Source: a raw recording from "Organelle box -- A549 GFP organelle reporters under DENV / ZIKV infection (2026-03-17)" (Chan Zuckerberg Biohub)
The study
Live human lung adenocarcinoma A549 cells, each well carrying one GFP-tagged marker (NPM1, H2BC21, ACTB, SLC3A2 or G3BP1), were imaged in 3D every 6 h on a spinning-disk confocal in four conditions: two uninfected replicate wells, Dengue virus and Zika virus. The collection allows organelle reporters and label-free cell appearance to be compared with and without infection.

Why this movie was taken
It is one field of an uninfected control well (A3), one of 18 uninfected fields with this marker, for comparison with Dengue (well C3) and Zika (well D3). Left: GFP-tagged ACTB, marking the actin cytoskeleton, as a maximum projection that may not span the full cell depth; gamma 0.7, fixed contrast, brightest parts can saturate. Right: label-free phase reconstructed from brightfield, one plane. Scale 0.353 µm per pixel. Only five frames, at 0, 6, 12, 18 and 24 h after the first; cells can move, divide or detach unseen between them. Filming began a few hours after virus was added to the infected wells. No correction for bleaching, drift or focus was added. Fields of one well may overlap. The field was not chosen for any event.

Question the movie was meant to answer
Without virus, how do cell number, shape, arrangement and the ACTB signal behave over 24 h, as a baseline for the infected wells?

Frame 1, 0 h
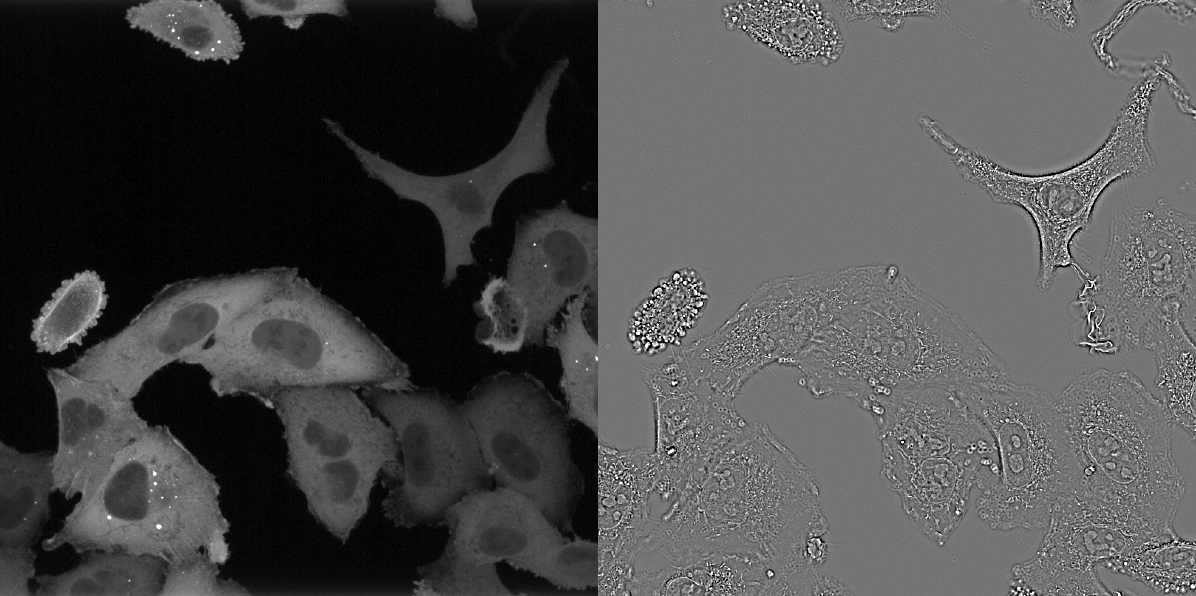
A549 cells are lung epithelial carcinoma cells that crawl, divide and form loose sheets by remodelling actin. ACTB-GFP reports both soluble monomers and filaments: filaments push out lamellipodia, brace the cortex and pull on adhesions, while monomers supply new growth. Dengue and Zika can disturb shape, adhesion and survival, so this uninfected well asks how much of that happens anyway over 24 h.

The culture is subconfluent, with patches of flat, adherent cells bordering open substrate into which they could spread or divide. Most ACTB signal is diffuse in the cytoplasm and weaker in nuclei, suggesting a large soluble pool that may hide fine filaments in the projection; thin ruffled rims at free edges mark likely sites of assembly. An isolated cell stretches between three extensions with concave sides, as expected of a contractile cell held at its tips. ACTB level varies among neighbours, probably through expression and thickness. One lower cell seems to hold two nuclei, from failed or recent division, or overlap.

Not every cell is flat: a compact cell beside the patch has a bright, knobbly cortex and granular phase texture, either stressed or weakly attached. Several cells carry bright ACTB puncta, perhaps aggregates or vesicle-associated actin. Such features therefore occur without virus.

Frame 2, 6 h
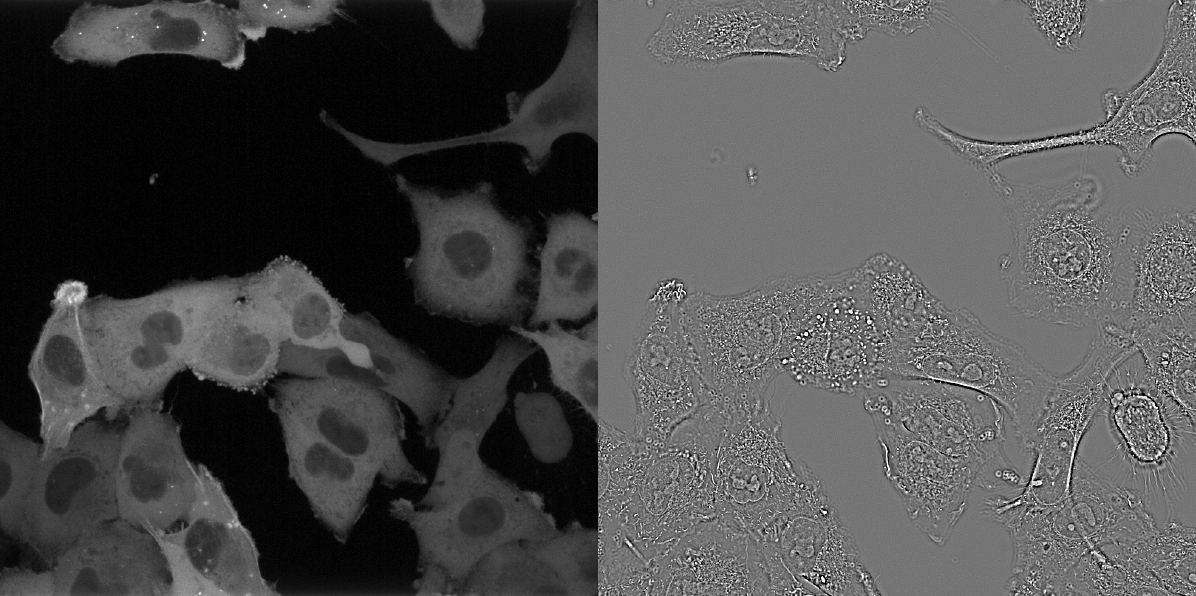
The uninfected cells are migrating and changing between compact and spread states, so six hours is enough to reorganise the patch. The three-armed cell has shifted its body away while one tip stays near its old anchorage, drawing that arm into a long tail: adhesion there probably releases more slowly than contraction pulls the cell forward. The knobbly cell at the top edge has apparently flattened and elongated, keeping its puncta, so its compact state was probably reversible. The compact cell beside the patch is gone; a spread cell with marginal actin bundles and a bright ruffled cap lies there, but could be a neighbour.

In the upper patch, two smaller nuclei with beaded cell margins lie near where one large nucleus was, suggesting an unseen division, though a cell could have moved in. At lower right, a rounded cell held by radiating retraction fibres is probably entering mitosis; detachment is possible. The lower two-nucleus cell remains undivided, favouring true binucleation over overlap.

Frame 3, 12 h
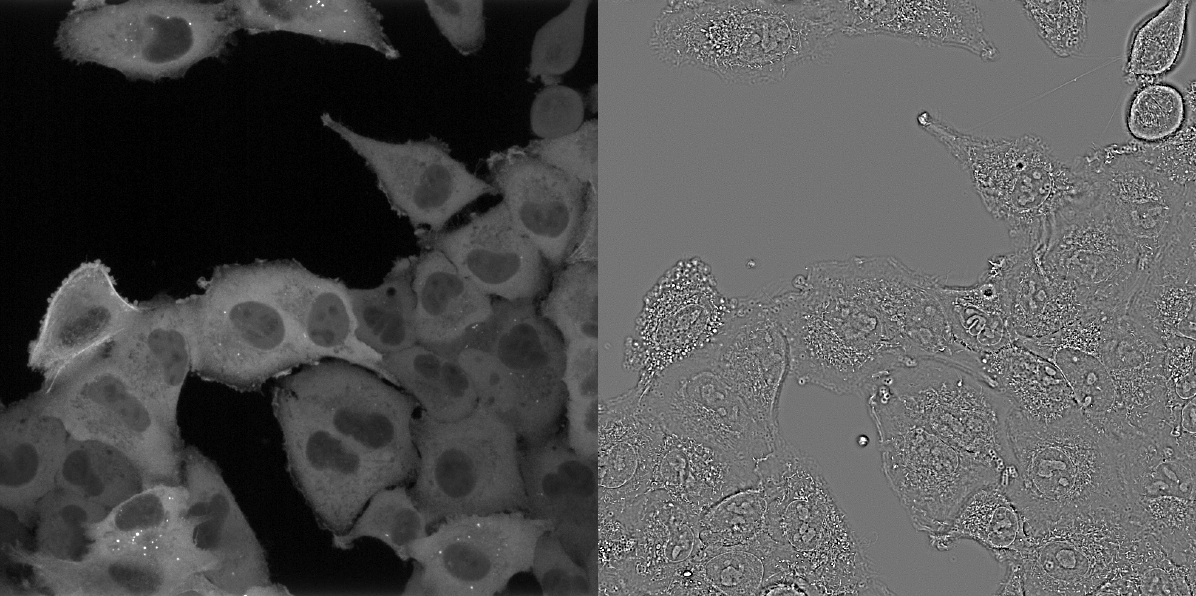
The loose patch on the right has closed into a nearly continuous sheet: cells that were separated by bare substrate at 6 h now abut or overlap, and ACTB-positive cells fill about 61% of the field, up from about 50%. Migration, spreading and probably division all contributed, but six-hour gaps prevent tracing each lineage. The rounded cell on retraction fibres is gone, with flat cells covering its site. Its evenly distributed ACTB and lack of a dark nucleus at 6 h fit mitosis, but its daughters cannot be identified.

The three-armed cell has probably rounded up and divided. Two compact, thick-edged cells touch near where its body lay, both with its low ACTB level, and fine threads run from them toward the old arm, like retraction fibres left when an arm is withdrawn. A flatter, granular cell now reaches to the old tip site. Its ACTB is about one and a half times brighter and matches the flat neighbour that touched the arm at 6 h, so that neighbour has probably advanced along the same adhesive path.

The beaded pair has spread with smoother margins, consistent with post-mitotic respreading. The leftmost bright cell now borders open substrate with thick actin cables and a knobbly margin like the compact cell's at 0 h, so blebby and spread states seem interchangeable. The binucleate cell has flattened without dividing.

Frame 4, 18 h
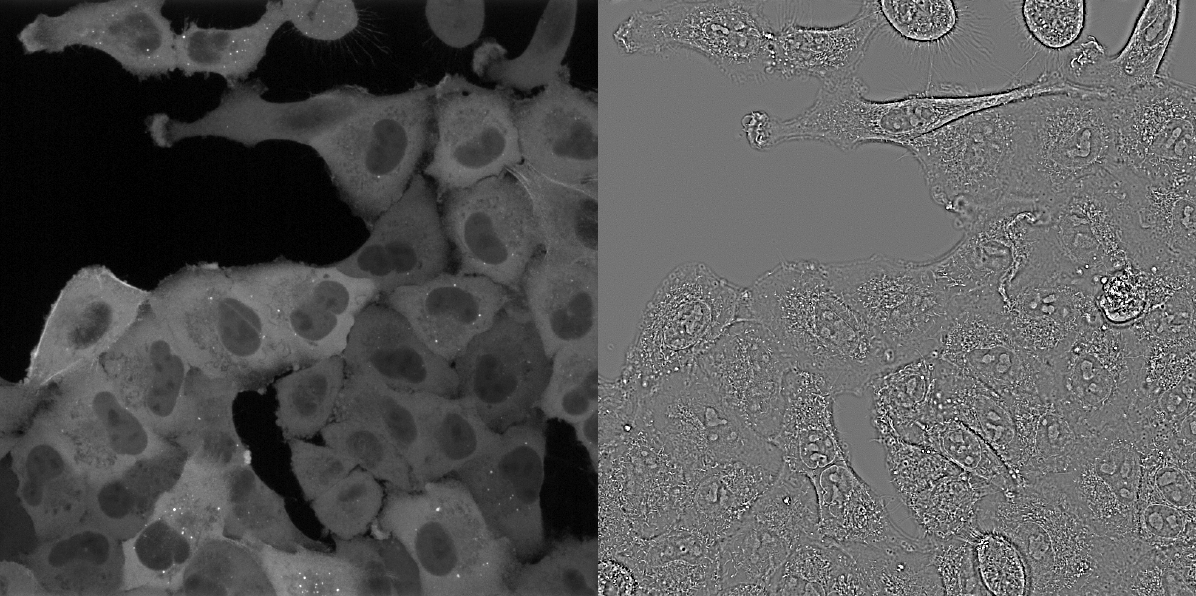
The sheet is still closing over bare substrate, and several cells are rounding within it. The gap between the left group and the binucleate cell's site has shrunk to a slit, with cells spreading in from both banks. Inside the binucleate cell's old outline lie four small, granular cells with faint nuclei, less cleared of ACTB than the parent's, as in newly re-formed nuclei. It has probably divided, perhaps into more than two, since in other lines binucleate cells can enter multipolar mitosis [PMC11287020]; neighbours moving in could supply some of them.

The long-held adhesion tip is gone, and the flat cell that occupied it has joined the sheet. Two dim cells, one slender and lying beside that flat cell and one at the upper right, both end in ruffled, bulbous protrusions. They are probably the rounded pair from 12 h, now respreading and crawling apart. The leftmost bright cell has flattened, its knobbly margin giving way to a smoother edge.

Two rounded cells at the top and one at the bottom hang on radiating retraction fibres, as in mitosis or partial detachment. At the right edge, cells with clear nuclei but no detectable ACTB-GFP fill what looks like a hole, so reporter-negative cells exist and a dark patch is not always bare. A granular, refractile body on the sheet has no clear ACTB counterpart, so it is probably a dead cell or remnant. Rounding and debris therefore occur without virus.

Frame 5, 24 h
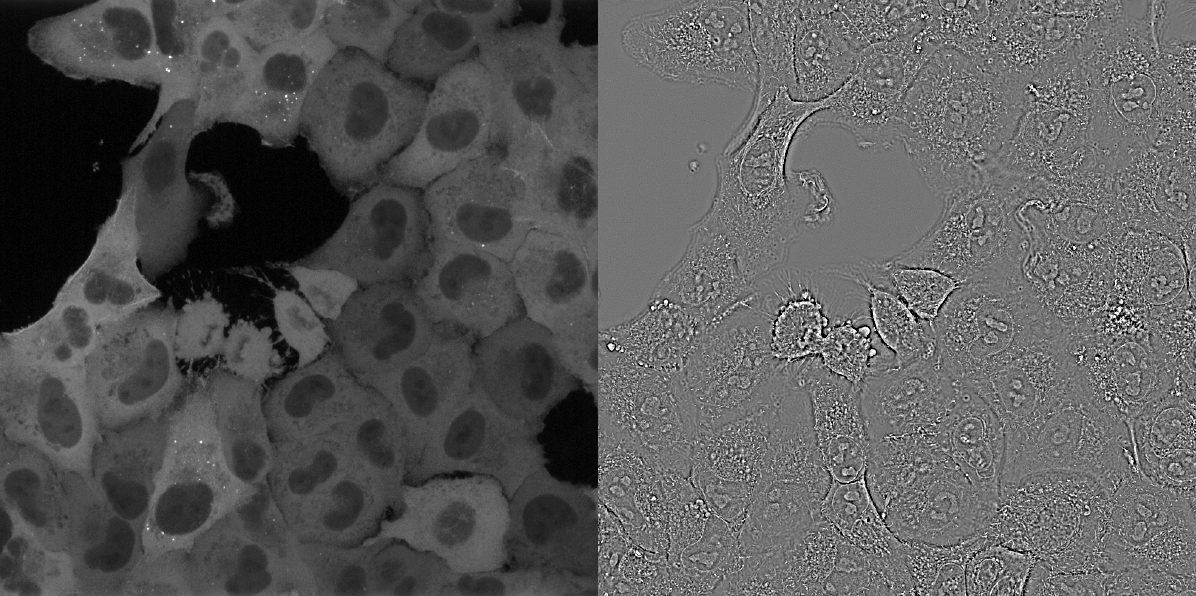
The uninfected cells are both dividing and closing the sheet, and ACTB-positive cells now cover about 84% of the field. Where two bright, flat cells lined the bay at 18 h, two pairs now lie with similarly high ACTB, probably daughters of both. One pair has matching, heavily blebbed bodies joined at a waist on retraction fibres, each with an ACTB-poor band that may be condensed chromatin. This fits cytokinesis, when cortical contraction drives blebbing as the cell splits; apoptosis is less likely, given the symmetry and lack of fragmentation. The neighbouring pair is small, compact and smooth with faint nuclei, like daughters starting to respread.

Where the four small cells lay, four larger, lobed nuclei now share one smooth outline, with only partial clefts visible in phase. They may be respread sister cells, as daughters often reoccupy the mother's footprint [PMC7614879], or cells that failed to separate.

A dim cell with a ruffled, crescent-shaped protrusion, probably the slender cell from 18 h, now helps bridge the upper and left groups, leaving an enclosed hole. The lower slit has closed, and flat cells cover the sites of the rounded cells at the top. The dark patch at the right edge still holds reporter-negative cells.

Without virus, A549 cells therefore gain cover, round, bleb and vary in ACTB signal, with no evident field-wide loss of adhesion or ACTB signal.

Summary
A549 cells cover substrate by coupling actin-driven spreading and migration with division. Actin assembly pushes free edges outward, contraction and adhesion shape the cell body, and rounding for mitosis briefly releases cells from their neighbours. At 0 h, flat cells formed loose patches beside open substrate, while knobbly, compact cells and a three-armed cell showed how widely shape varied. By 6 h the patch had rearranged. One arm was stretched over a stationary tip, a cell had rounded on retraction fibres, and a probable new sister pair lay in the upper patch.

By 12 h the right side was a nearly continuous sheet, and the three-armed cell had probably rounded and divided while a brighter neighbour took over its tip site. By 18 h the lower gap was a slit, three cells had rounded at the top and bottom, and four small cells filled the binucleate cell's outline. By 24 h the slit had closed and cells bridged the upper and left groups around a hole. The probable sisters had apparently been replaced by two daughter pairs, one still blebbing in cytokinesis. Bare substrate persisted at the upper left and in the hole, so closure was incomplete.

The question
The movie answers partly. By eye, nuclei rise from about 20 at 0 h to over 40 at 24 h, and ACTB-positive cover rises from about 43% to 84% of the field. Division probably contributes, but cells also cross the field edges, so this is not a growth rate. Cells become more crowded and isolated shapes give way to sheet-like packing, clearest between 0, 12 and 24 h. ACTB-GFP stays mainly diffuse and weaker in nuclei, with puncta, ruffles and variable brightness; its median level within cells changes little, so there is no field-wide loss. A few cells lack detectable ACTB-GFP, so dark patches overstate bare substrate. Rounding at 6, 12 and 18 h and blebbing at 24 h show that these are poor signs of infection alone. Two other uninfected fields, one in the replicate well, also fill in, to about 92%, with rounded cells and puncta. These few fields cannot define normal variation or show a viral effect, and six-hour gaps hide rates and fates.

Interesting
1. The probable sisters at 6 h seem to divide close together by 24 h. The blebbing pair implies a cycle of roughly 18–24 h, and shared inheritance could keep sisters in step. Confidence is low to moderate because identity is inferred. Tracking every 10 minutes with a nuclear and a cell-cycle reporter would test it.

2. Bright puncta recur in only some cells at every time point, including cells near the lower left. They could be tagged-actin aggregates, actin on vesicles, or autofluorescent lysosomes. The pattern is clear but its cause is not. Untagged cells, phalloidin and LAMP1 staining would separate these.

3. A two-nucleus cell persists from 0 to 12 h, four small cells with faint nuclei occupy its outline at 18 h, and four lobed nuclei share one smooth outline there at 24 h. The binucleate cell may have divided into more than two; in other lines binucleate cells can enter multipolar mitosis [PMC11287020]. Incoming neighbours or incomplete separation remain possible. Confidence is low to moderate. Membrane, centrosome and histone markers with frequent 3D imaging would show its fate.

